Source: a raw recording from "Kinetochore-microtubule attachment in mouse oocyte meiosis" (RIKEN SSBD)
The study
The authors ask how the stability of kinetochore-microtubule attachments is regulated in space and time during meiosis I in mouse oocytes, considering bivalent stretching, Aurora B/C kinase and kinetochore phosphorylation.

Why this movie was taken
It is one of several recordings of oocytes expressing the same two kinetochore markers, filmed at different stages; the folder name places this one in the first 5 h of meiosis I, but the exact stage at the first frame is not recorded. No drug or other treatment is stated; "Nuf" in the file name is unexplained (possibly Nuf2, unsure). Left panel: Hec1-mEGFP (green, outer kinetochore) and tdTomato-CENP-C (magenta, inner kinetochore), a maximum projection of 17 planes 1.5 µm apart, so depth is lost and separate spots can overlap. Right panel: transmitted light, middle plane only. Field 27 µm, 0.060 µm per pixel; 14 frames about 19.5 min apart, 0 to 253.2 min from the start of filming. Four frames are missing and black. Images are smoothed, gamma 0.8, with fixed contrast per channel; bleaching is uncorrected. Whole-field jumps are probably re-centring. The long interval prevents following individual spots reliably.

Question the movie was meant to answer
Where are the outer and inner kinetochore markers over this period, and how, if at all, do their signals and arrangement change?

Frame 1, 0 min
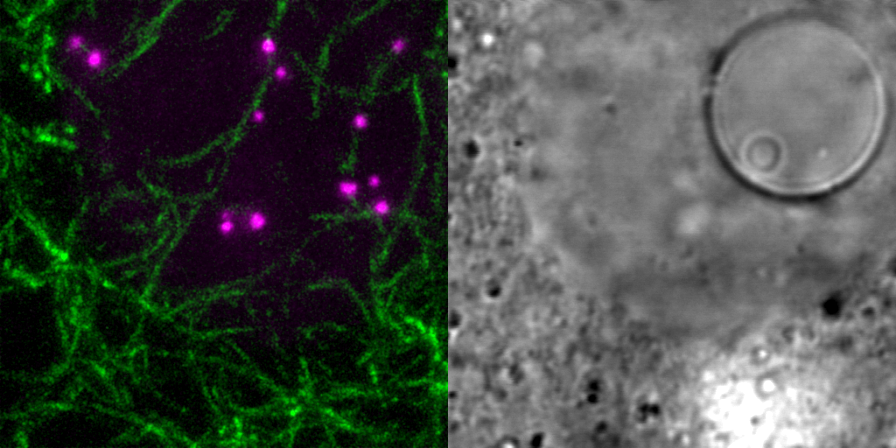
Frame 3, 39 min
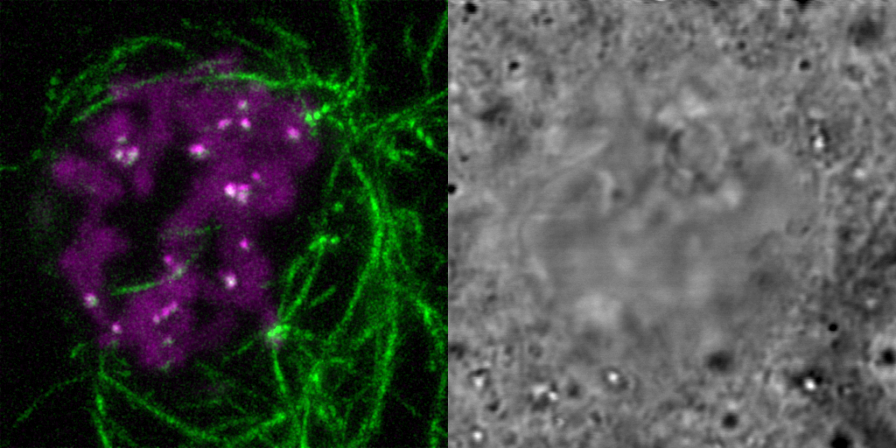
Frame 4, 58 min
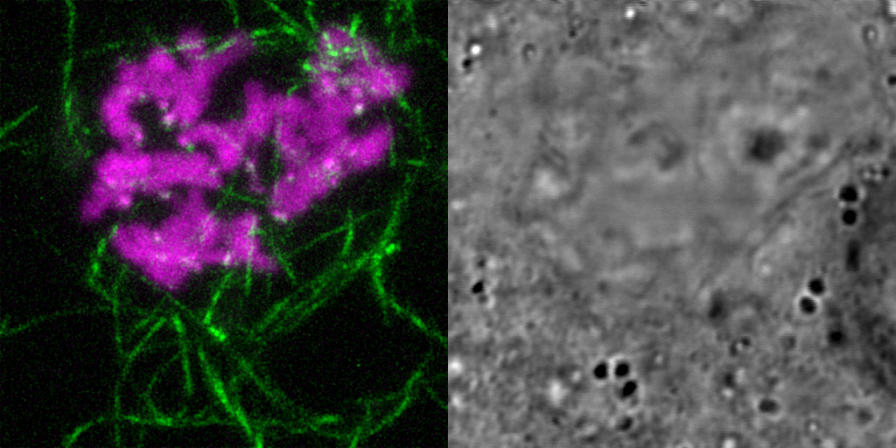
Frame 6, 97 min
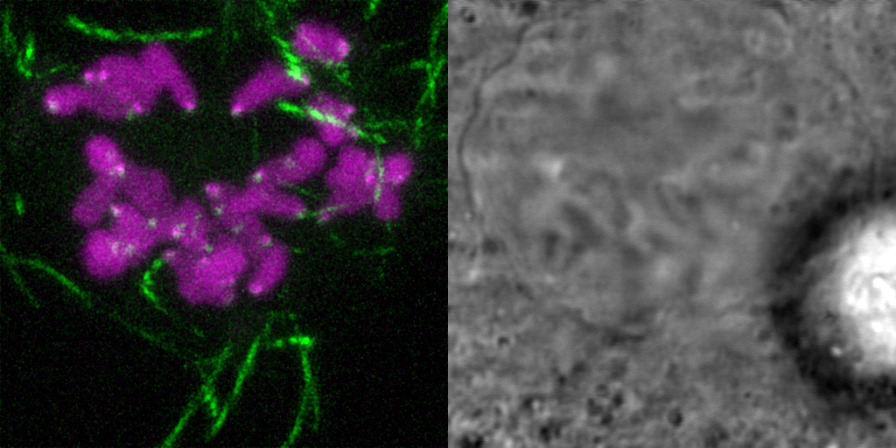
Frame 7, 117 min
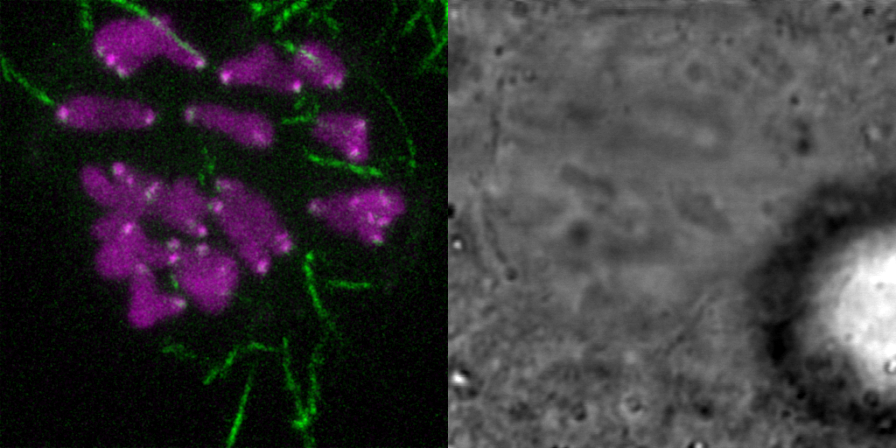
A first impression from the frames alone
Hec1 leaves cytoplasmic filaments but stays at kinetochores and in a chromosome-centred zone. Frames: Hec1 lines a dense filament network at 0-58 min. The filaments shorten into sparse thick fragments by 97-136 min and are nearly gone at 175 min, while kinetochore Hec1 persists and a diffuse Hec1 zone around the bivalents remains. Known: Ndc80 complex binds microtubules, and Aurora phosphorylation of Hec1 weakens that binding. Inference: the oocyte either dismantles these stable-looking bundles, releases Hec1 from them through phosphorylation, or rebuilds microtubules near the chromosomes as fine unresolved fibres. If release is the cause, the filaments would act as a built-in reporter of Hec1-microtubule affinity across the whole cytoplasm. Bleaching alone would not spare the kinetochores, though exchange at kinetochores or a shifted volume could contribute.

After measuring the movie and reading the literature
Hec1-coated threads vanish as egg meiosis begins
In four of four mouse eggs entering meiosis, a tagged chromosome-attachment protein (Hec1) first coats threads around the nucleus; over some four hours most of these coated threads disappear from view, without all fading in proportion, while the protein stays at the chromosomes' attachment sites.

A mouse oocyte leaving prophase replaces its cytoplasmic microtubules with a spindle. Whether the loss of Hec1 filaments reports dismantling or release cannot be decided here: there is no tubulin channel, Hec1 mutant, kinase inhibitor or whole-oocyte volume.

What is seen is firm. Exogenous Hec1-mEGFP decorates a filament network around the germinal vesicle. Its measured length falls from 344 um to 77 um at 136 min and 11 um at 175 min, at all four thresholds. Net loss occurs in 4 of 4 early oocytes, though 3 of 4 rebound at some point, and one 5 h oocyte and one MII egg have few filaments. Kinetochore Hec1 persists, which excludes bleaching. Two corrections apply. At frame 1 there is little kinetochore Hec1, so it arrives and then stays; in L17 it is already there while the nucleolus is visible. The diffuse zone forms during M-phase entry rather than remaining from before.

Release by phosphorylation, if proportional, should dim every filament alike. Early frames scaled to the later length predict dimmer survivors than observed in 54 of 55 comparisons over four oocytes. This removes only that simple version. Subtracting a fixed amount from every filament fits about as well (survivors brighter in 24 of 55), and survivors are mostly no brighter than the brightest equal length of the early network. Bright bundles may therefore survive detection after losing some Hec1. Rods within the spindle zone were dimmer than those outside in 19 of 37 frames, so no chromosome-centred gradient appears, although projection mixes depths.

Projection and excerpting matter. A stack about 24 um deep in a 27 um field samples a small, shifting part of the oocyte, and maximum projection hides overlap and prevents mass balance. They could produce the rebounds and part of the loss, but poorly explain the same net loss in four oocytes.

I infer that cytoplasmic microtubule dismantling is the leading cause (about 0.45), as human interphase arrays are dismantled at mitotic entry (PMC5778756), with non-proportional release next (about 0.27). The nearest opened result is PMC3659288: Hec1 lies outside the germinal vesicle and moves to kinetochores after breakdown. What is left is the filament form of that outside pool and its time course, in oocytes given tagged Hec1, perhaps with Nuf2 (compare PMC7253481). Only the source abstract was available. The proposed use as an affinity reporter is unproven; tubulin with wild-type, 9A and 9D Hec1 over the whole oocyte would decide.

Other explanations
1. Hec1 release from persisting microtubules: about 0.27. Proportional form: contradicted (54 of 55). Fixed-amount, cooperative or bundle-selective form: compatible with a check. For: Aurora phosphorylation weakens Hec1 binding (established); the spindle region shows haze but no Hec1 fibre in the presence of bright rods. Against: no spatial gradient (19 of 37), though a cell-wide kinase would give none.
2. Changed sampled volume or transport out of view as the main cause: about 0.15. For: shallow stack, shifting field, rebounds in 3 of 4. Against: net loss in 4/4, sparse in both later-stage movies.
3. Bleaching alone: under 0.02. Kinetochore and zone green are flat or rising.
4. Hec1(-Nuf2) polymers, not microtubules, dissolving: about 0.08. No tubulin channel; rigid rods at 5 h permit it.
5. Mixture of these: the rest. Rebuilding of spindle microtubules as unresolved fibres can accompany any of them; the zone is 3-4 times brighter in green but also about 2 times in red.

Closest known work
Nearest: PMC3659288 (passages opened): in mouse oocytes most Hec1 is outside the germinal vesicle with cyclin B2 and clearly joins inner kinetochore proteins as foci only after GVBD. Same: relocation and rough timing. Left as new: the filament form of the outside pool, and its length and brightness over time (4 oocytes).
PMC5778756 (passages opened): human cells dismantle interphase microtubules in two steps at mitotic entry; failure to release a stabilising MAP leaves microtubule clumps. Same: network loss at M-phase entry, remnants. Different: somatic cells, fast, other protein, tubulin imaged.
PMC7253481 (passages opened): mouse oocytes injected with Ndc80-mEGFP, or Ndc80-sfGFP with Nuf2, and tdTomato-CENP-C. Same tagging; makes 'Nuf' = Nuf2 plausible. No filaments in passages read.
PMC12214816 (passages opened): NDC80 WT/9D/9A in mouse oocytes; reagents for the test; no filaments in passages read.
Not opened, search abstracts only: PMC5051731 (MTOC asters move centripetally), PMC12056248 (AURKA phosphorylates HEC1 in oocytes).

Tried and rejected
The first ridge mask counted kinetochore chains; replaced. Constant median brightness is biased by the threshold; proportional-dimming models were used. My first reading, that filaments are lost one by one with survivors fully loaded, is withdrawn: fixed-amount subtraction and the brightest-equal-length comparison do not support it over partial release. A global-background version also had main frames 6-10 brighter than proportional dimming, but its printed table was cut off, so no total is given. A release gradient around chromosomes was not found (19 of 37). Radial rods: mean 2D angle 10-33 degrees in L22 and mostly 15-32 in L25, but 24-48 in main and 19-44 in L17 (random 45), so radial order is not general. Mass balance not attempted (maximum projection, partial volume). Rods in the 1-min movie leave the planes too fast to follow by eye.

